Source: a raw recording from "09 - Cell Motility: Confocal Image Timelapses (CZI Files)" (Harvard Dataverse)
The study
Cells carrying a constitutive red reporter were imaged hourly in hydrogels (3D culture inferred) in four sessions. Conditions are Control, Stiff and CondMed, inferred from names to mean untreated, gel stiffening and conditioned medium, each with three gels and three fields per gel. Species, cell type and gel composition are not stated.

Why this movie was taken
It is one of many recordings made to track cell motility: Control, gel 3, field 2, first session. Both panels show the same 639 µm field (10x/0.30 confocal, 1.07 µm per original pixel, images shrunk). Left, grey: red reporter, maximum projection of 27 planes (nominal step 5.67 µm), so depth is lost. Right: the same signal in red over brightfield of the middle plane only, used by the authors to track gel drift. There are 11 frames, 1 h apart, labelled hours 2-12; what hour 0 marks is unknown. Contrast is fixed within the movie and the brightest parts saturate. Drift in xy and focus is uncorrected: motion shared by the whole field is gel or stage drift, and cells may brighten or fade by changing depth. Brightfield objects without red may still carry reporter. Large round outlines are unidentified.

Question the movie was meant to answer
Do individual cells in a control hydrogel change position or shape over these 10 hours, apart from drift of the whole field, and if so how?

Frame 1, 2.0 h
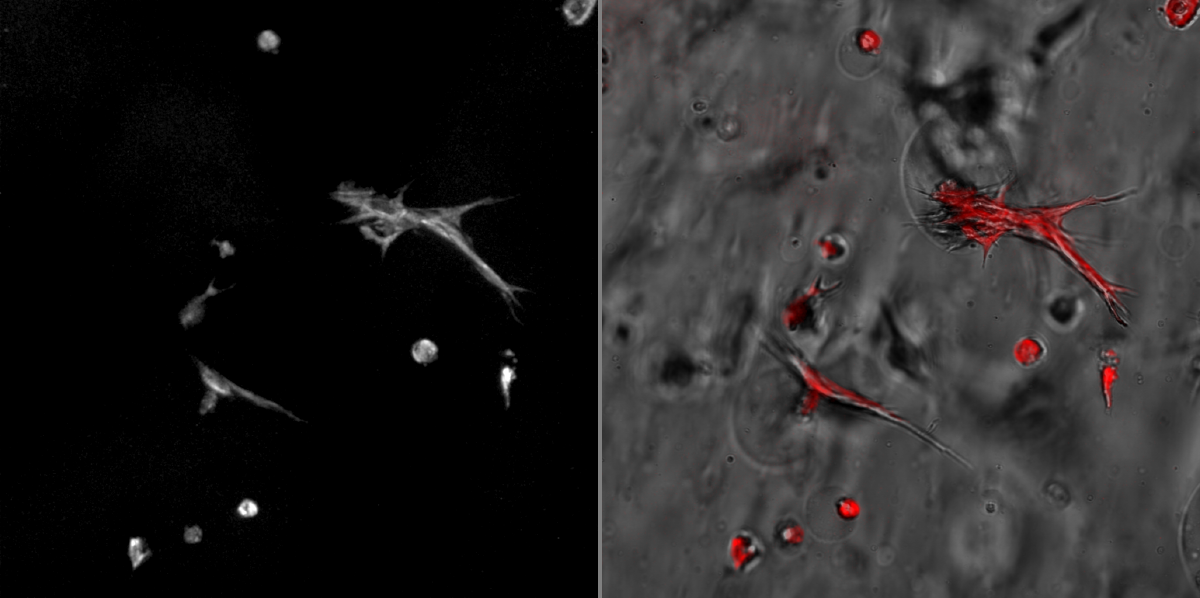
Cells carrying a constitutive reporter sit in a hydrogel, apparently embedded in 3D. The reporter marks where each cell is and how far its body extends, but says nothing about activity. In other 3D gels, mesenchymal-type cells move by pushing out actin-based protrusions, gripping the matrix through integrins, and contracting with myosin to pull the body forward. They must squeeze through the network or degrade it, so a confined cell may stay round and stationary. This untreated control asks how much cells move or reshape without imposed stiffening or conditioned medium.

At 2 h the population is already mixed. The largest structure spans roughly 250 µm, with a ragged, spiky end overlapping an unidentified round outline and two long arms reaching the opposite way. Its size and streaky interior suggest one very spread cell or several aligned cells; the projection cannot decide. Below it, a spindle-shaped cell extends a thin process, traced further in brightfield than by the reporter, and a small neighbour bears a short forked protrusion. Several others are compact and round, about 25 µm across, without visible protrusions; they could be confined, not yet spread, or unhealthy. A bright, tapered cell with a granular end may be retracting or damaged. Motion cannot be judged yet.

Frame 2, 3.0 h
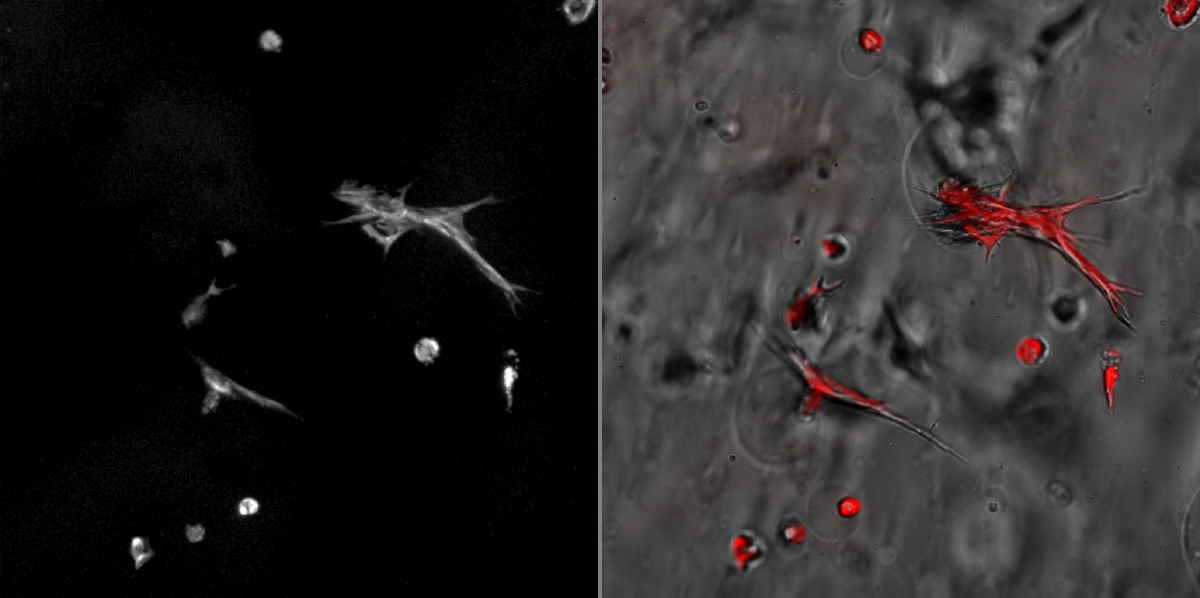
Over this hour the cells remodel their edges but stay put. The round and compact cells all shift by the same few micrometres, which is gel or stage drift rather than migration.

The largest spread structure is the most active. At its ragged end, the reporter in a thin spike reaches roughly 20 µm further into the gel, while its main body and branch points hold their positions. This is probably actin-driven probing or attachment without enough traction to pull the body along, though the reporter cannot show actin or adhesion, and cytoplasm filling a thread that was already there could look similar. On the opposite side, bright reporter reaches less far along the upper arm, but brightfield still shows the arm at full length, so this looks like dimming or a focus change rather than retraction.

The tapered cell's tail lengthens by about 4 µm. The small cell above the forked one draws in a short protrusion, and the spindle cell's long process may have shortened slightly. The round cells stay round; the central one's reporter becomes patchier, which could reflect internal rearrangement or a depth change.

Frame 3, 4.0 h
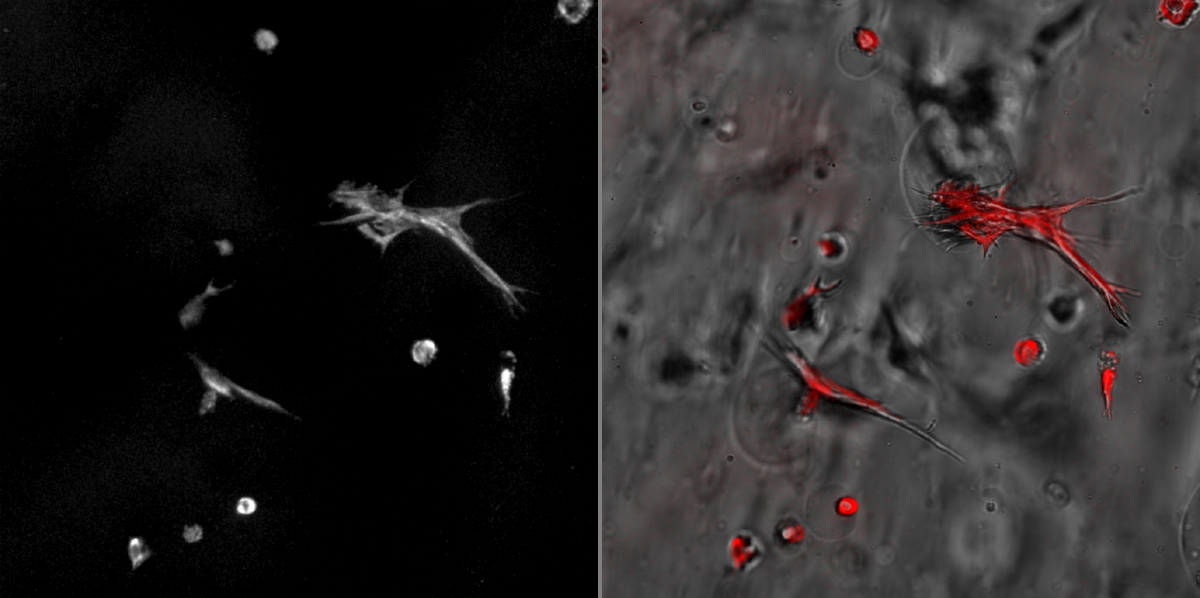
The spread cells hold their reach this hour while only fine edges change, so their protrusions look more like anchors than drivers of movement. Round and spread cells again move together by about 2-3 µm, which is drift. The largest structure's branch points and both arms keep their relative positions, and the spike that lengthened last hour persists without clear further growth. Persistence suggests it has gripped the matrix, probably through integrins. Brightfield resolves more separate fine projections along the ragged lower edge, which could be fresh probing or a small focus shift.

The spindle cell's process and the forked cell's prongs keep their length, so last hour's possible shortening is not continuing.

The tapered cell's thin tail extends by a further 4 µm or so and splits into two short tips while its granular end stays put. This weakens the idea that the whole cell is retracting, though damage at the granular end remains possible. The round cells remain round; reporter redistributes inside two of them, from internal rearrangement, rotation or depth change.

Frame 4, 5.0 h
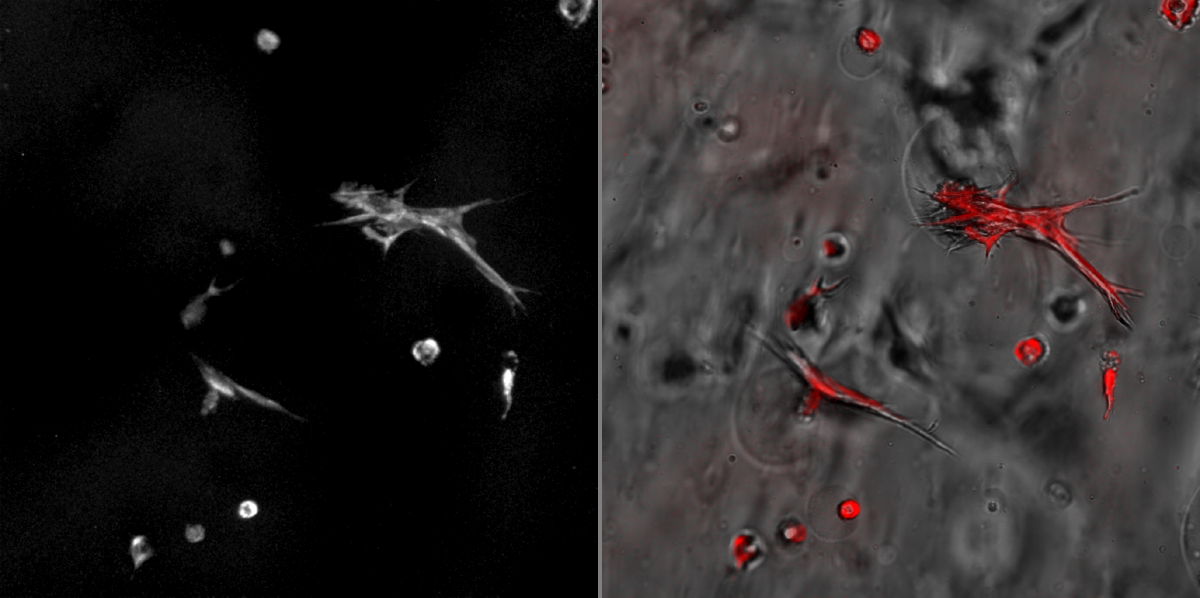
The forked cell resumes probing its surroundings, while every spread cell's body stays anchored. The round cells mark a shared drift of only about 2 µm. Beyond that, the forked cell's longer prong extends by about 7 µm in brightfield while the fork's junction stays put. Renewed growth from a fixed base suggests local actin assembly without enough traction to carry the cell forward. The largest structure's leading spike keeps its reach.

The spindle cell is ambiguous: its reporter reaches further along the process, while the sharp brightfield tip lies about 12 µm nearer the body, with a faint thread still continuing beyond it. A tilted process moving relative to the middle plane could explain both, so this is not clear growth or retraction.

The tapered cell's thin tail lengthens slightly again and bends, and a small bulge on its side smooths away, further weakening simple retraction. The small cell above the forked one loses its angular outline and about a quarter of its reporter while the round cells keep theirs; rounding up, moving in depth or leaking could explain this. The central round cell stays in place, though its reporter rearranges into a more lobed pattern, possibly from rotation.

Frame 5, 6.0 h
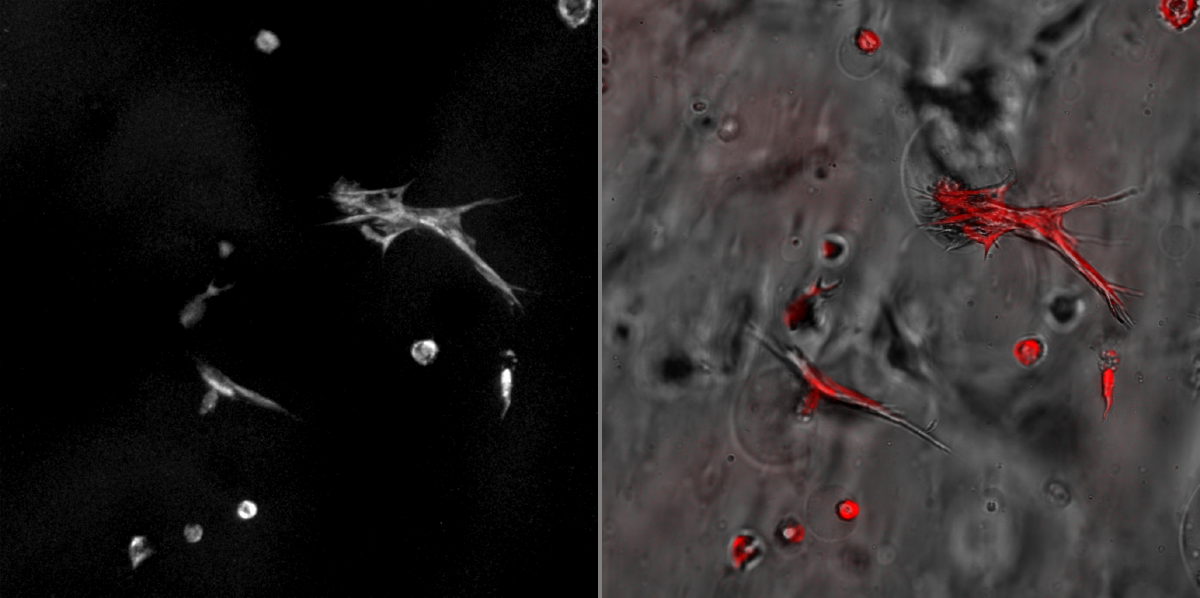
The largest structure fills in one edge this hour while the forked cell pulls back a tip, so protrusion and retraction go on side by side and no body advances. Shared drift is only about 1-2 µm. Reporter and the brightfield edge now form a straight, taut margin between the ragged tuft and the neighbouring upward prong, where there was a notch. This is probably local spreading between two anchored points, with contractile tension straightening the edge, though a tilt in depth could contribute. Both long arms keep their branch points. In the leading spike the firm reporter ends about 4-6 µm nearer the body, but faint signal still reaches almost as far as before, so the spike is thinning rather than clearly retracting.

The forked cell's longer prong draws back by about 7 µm, undoing its extension, which favours reversible probing over lasting attachment. The spindle cell's reporter ends well short of its earlier reach while its sharp brightfield tip moves only about 3 µm, and the faint thread beyond it persists, so slight retraction or dimming are both possible.

The tapered cell's tail keeps its length, and the round cells stay round and in place.

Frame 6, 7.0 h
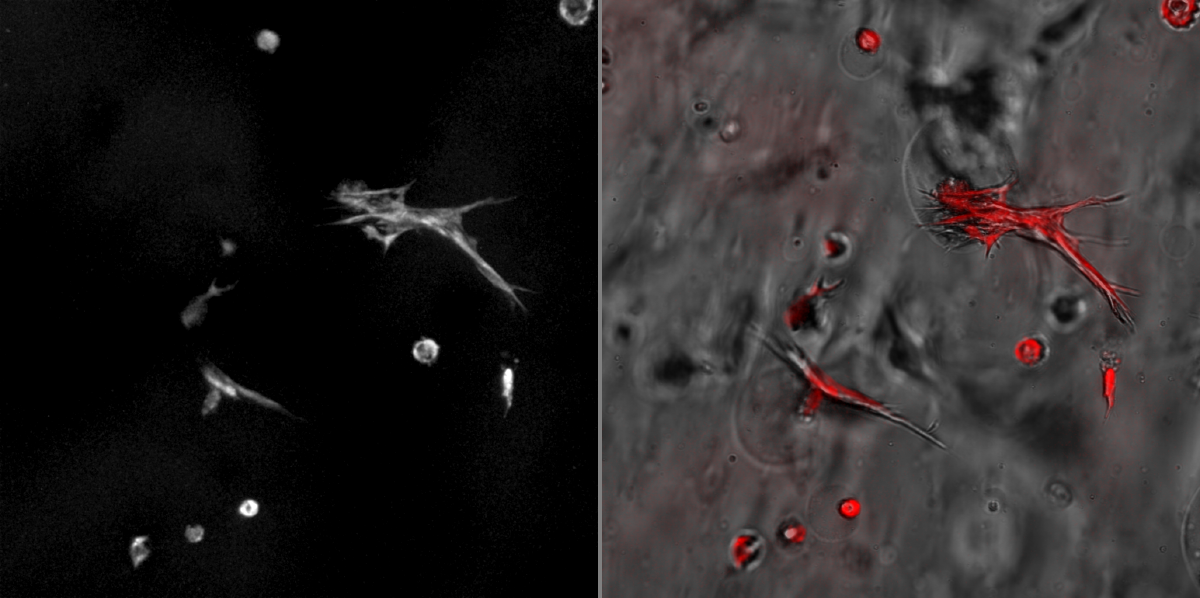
The largest structure begins to thin its upper arm this hour, while the other spread cells mostly hold their ground. Shared drift is about 1-3 µm. The dark, solid part of the upper arm ends roughly 15-20 µm closer to the body than an hour ago, although its reporter, always fainter there, falls back by only a few micrometres. Withdrawal of cytoplasm from the arm's end is plausible, but the end leaving the middle plane would look much the same. The branch points and leading spike hold, and the straight margin beside the ragged tuft persists, which supports a stable edge under tension between two anchored points over a passing tilt. The lower arm's tip extends slightly.

The tapered cell keeps its tail, which in brightfield now ends in a fine thread, while reporter becomes weaker along that thread. At its granular end, the largest reporter-filled lump loses its signal within the hour, though the granules remain in brightfield. Rupture or leakage of a bleb would fit, so damage there is more plausible.

The spindle cell's reporter reaches slightly further along its process while the sharp brightfield tip lies nearer the body, so retraction is again uncertain. The forked cell's prongs and the round cells are essentially unchanged.

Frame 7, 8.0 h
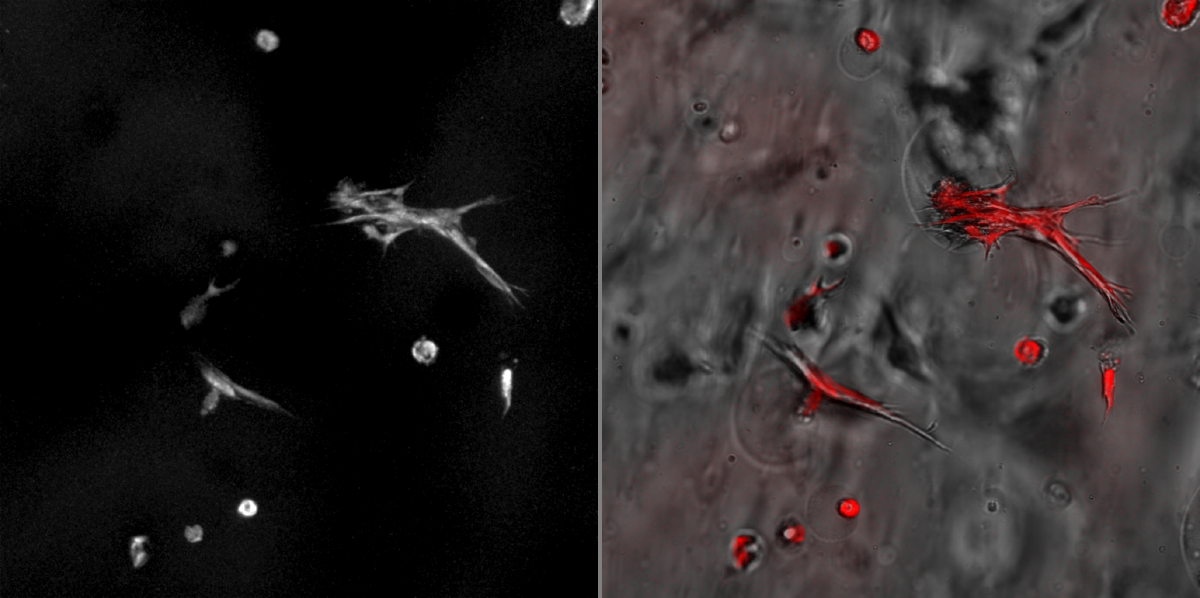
The forked cell renews its probing this hour, while the largest structure gives up fine tips at several edges; all bodies stay fixed. Shared drift is only about 1-2 µm. The forked cell's longer prong re-extends by about 6 µm in reporter and brightfield, again from a fixed junction. In the largest structure, the branch points, taut upper margin and upward prong stay in place. Its leading spike shows no clear change. One fine spike on the ragged tuft shortens by about 10 µm while its neighbour persists, and the side branch near the lower arm's end shortens by a similar amount and divides into two tips. A bead-like swelling appears along the upper arm, whose outer part is now only a faint strand; cytoplasm drawn back along a strand that stays attached would look like this, though refocusing is possible.

The tapered cell's tail stays extended as a fine thread with little reporter, while its granular end stays put. A thread that keeps its length fits a tip still held by the matrix better than steady retraction, though the granular end may still be damaged.

In the spindle cell, brightfield shows the sharp part of the process slightly longer, with no consistent change in reporter reach. Reporter reach therefore seems a poor guide to length in such thin, dim processes. The round cells stay round and in place.

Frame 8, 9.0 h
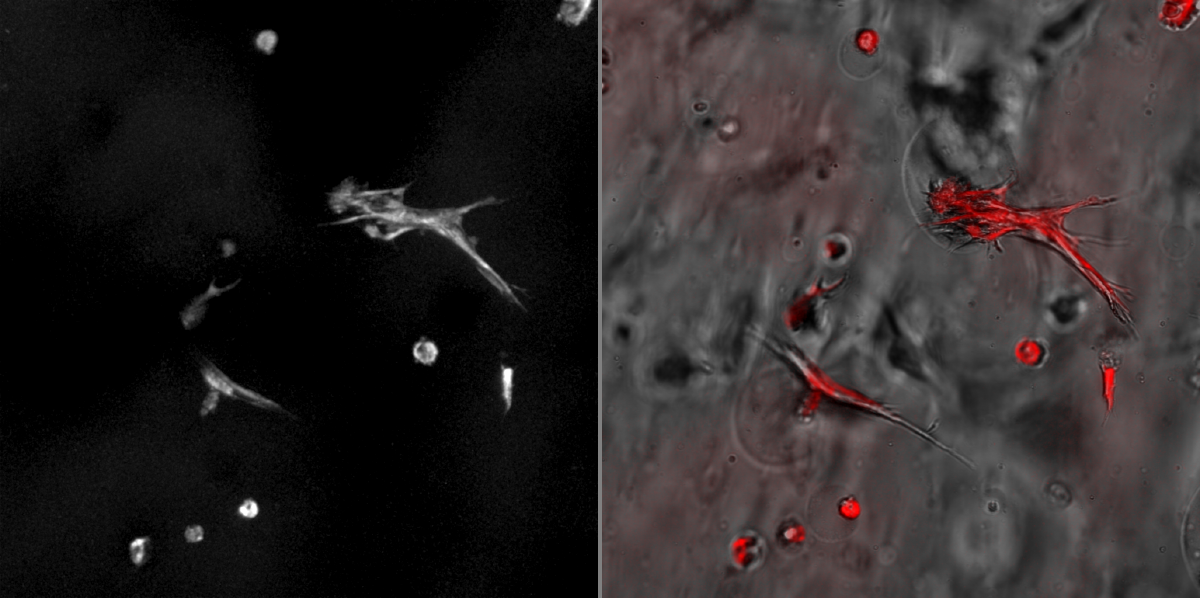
The largest spread structure withdraws a lateral anchor this hour, while its body still goes nowhere. Shared drift is under 1 µm. Reporter in the pointed spike on its lower flank pulls back by roughly 17 µm and the reporter edge there relaxes into a smooth curve. Brightfield keeps a thin, faint stub where the spike was, and a short projection beside it lengthens by about 5 µm. A likely cause is loss of matrix grip at that tip followed by actomyosin contraction, with probing starting next to it, although tilting could contribute. The ragged tuft also rounds up as its remaining long fine spike is lost. The opposite taut margin, the leading spike and the branch points hold, so this is local release, not rear detachment during migration.

The spindle cell's sharp brightfield tip now lies about 27 µm further out, with reporter reach nearly unchanged or weaker. It follows a faint thread already visible there in earlier hours, so a thin process entering the middle plane fits better than rapid growth.

The tapered cell keeps its tail thread while reporter withdraws about 5 µm from it, and one more granule loses its reporter, favouring blebbing or damage confined to that end. The forked cell's longer prong gains a few more micrometres. The central round cell's reporter forms a more even ring without displacement.

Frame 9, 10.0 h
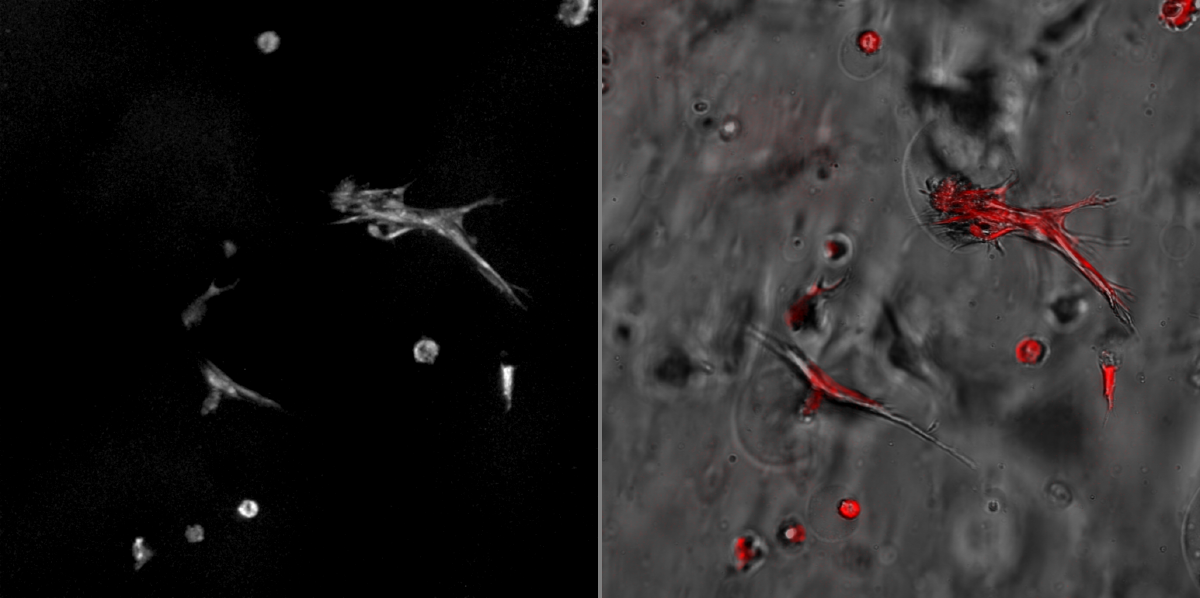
The spread cells keep their bodies and main anchors this hour, and no body advances. Shared drift is about 1 µm. The largest structure keeps its branch points, its lower arm and the taut upper margin. Its released flank spike has not regrown, which favours real loss of grip over a brief tilt out of view, while the short projection beside it is slightly longer. The upper arm now ends bluntly in brightfield, about 25 µm short of its reach at the start, with a shaggy swelling behind the end. That favours withdrawal of the arm's outer part, though the faint strand beyond may simply be out of focus.

The leading spike's reporter ends nearer the body, and the spindle cell's reporter ends about 15 µm short of before. The spindle process still reaches just as far in brightfield, and cells and background haze have dimmed together, so fading explains the spindle; the spike cannot be judged.

The forked cell's longer prong extends further as a thin, beaded thread. The lowest compact cell's reporter breaks into smaller, irregular patches while its brightfield outline changes little, from internal rearrangement, rotation or early damage. The tapered cell keeps its tail thread.

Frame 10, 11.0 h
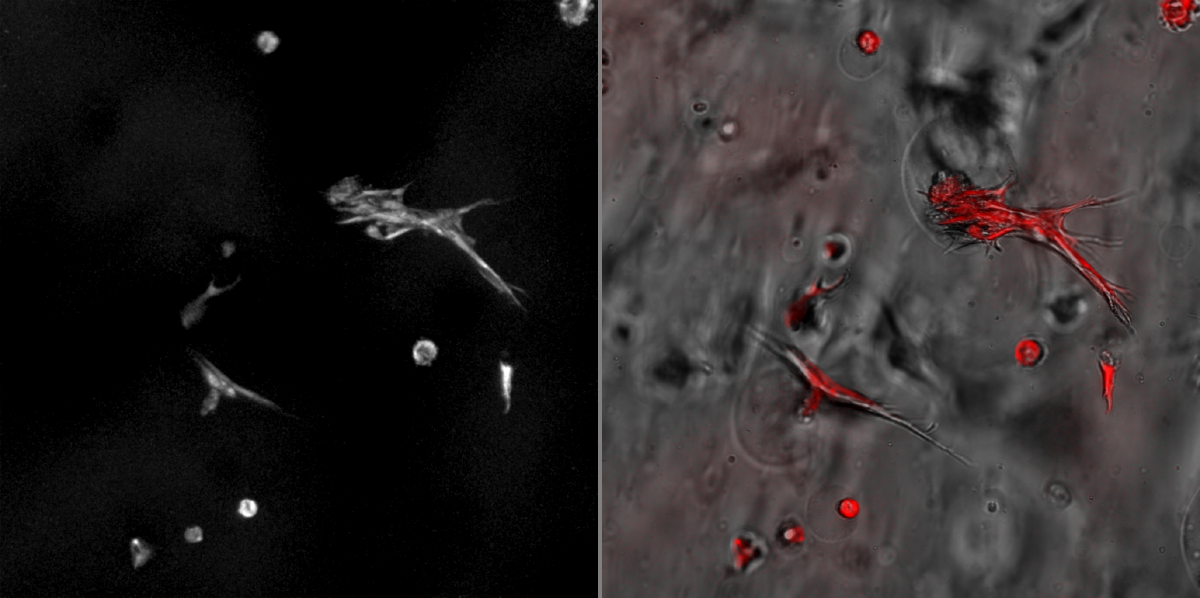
The tapered cell releases the end of its tail this hour, and no cell body migrates; shared drift is only about 1 µm. The fine thread that carried the tail some 15 µm beyond its reporter disappears from brightfield, leaving a short hooked stump. At the opposite end, the body's edge spreads about 3 µm into the granules, which themselves regain no reporter. Loss of grip at the tail tip would fit, with the cell's contents shifting the other way, though the thread could also have left the focal plane.

The spindle cell's reporter returns along both ends, reaching about 15 µm further down the long process, while its brightfield tip stays put. Background haze rises too, so last hour's shortening was dimming, not contraction. With signal restored, the largest structure's leading spike still ends roughly 6-7 µm closer to the body, so it is probably retracting, although a depth change could contribute. The ragged tuft beside it spreads outward by about 5 µm, while the branch points and taut upper margin hold. A thin strand is again visible beyond the upper arm's blunt end, so that end had not been lost completely. Local tip withdrawal without displacement fits small adhesions releasing while others keep the cell anchored.

The forked cell's prongs persist, and the round cells stay round.

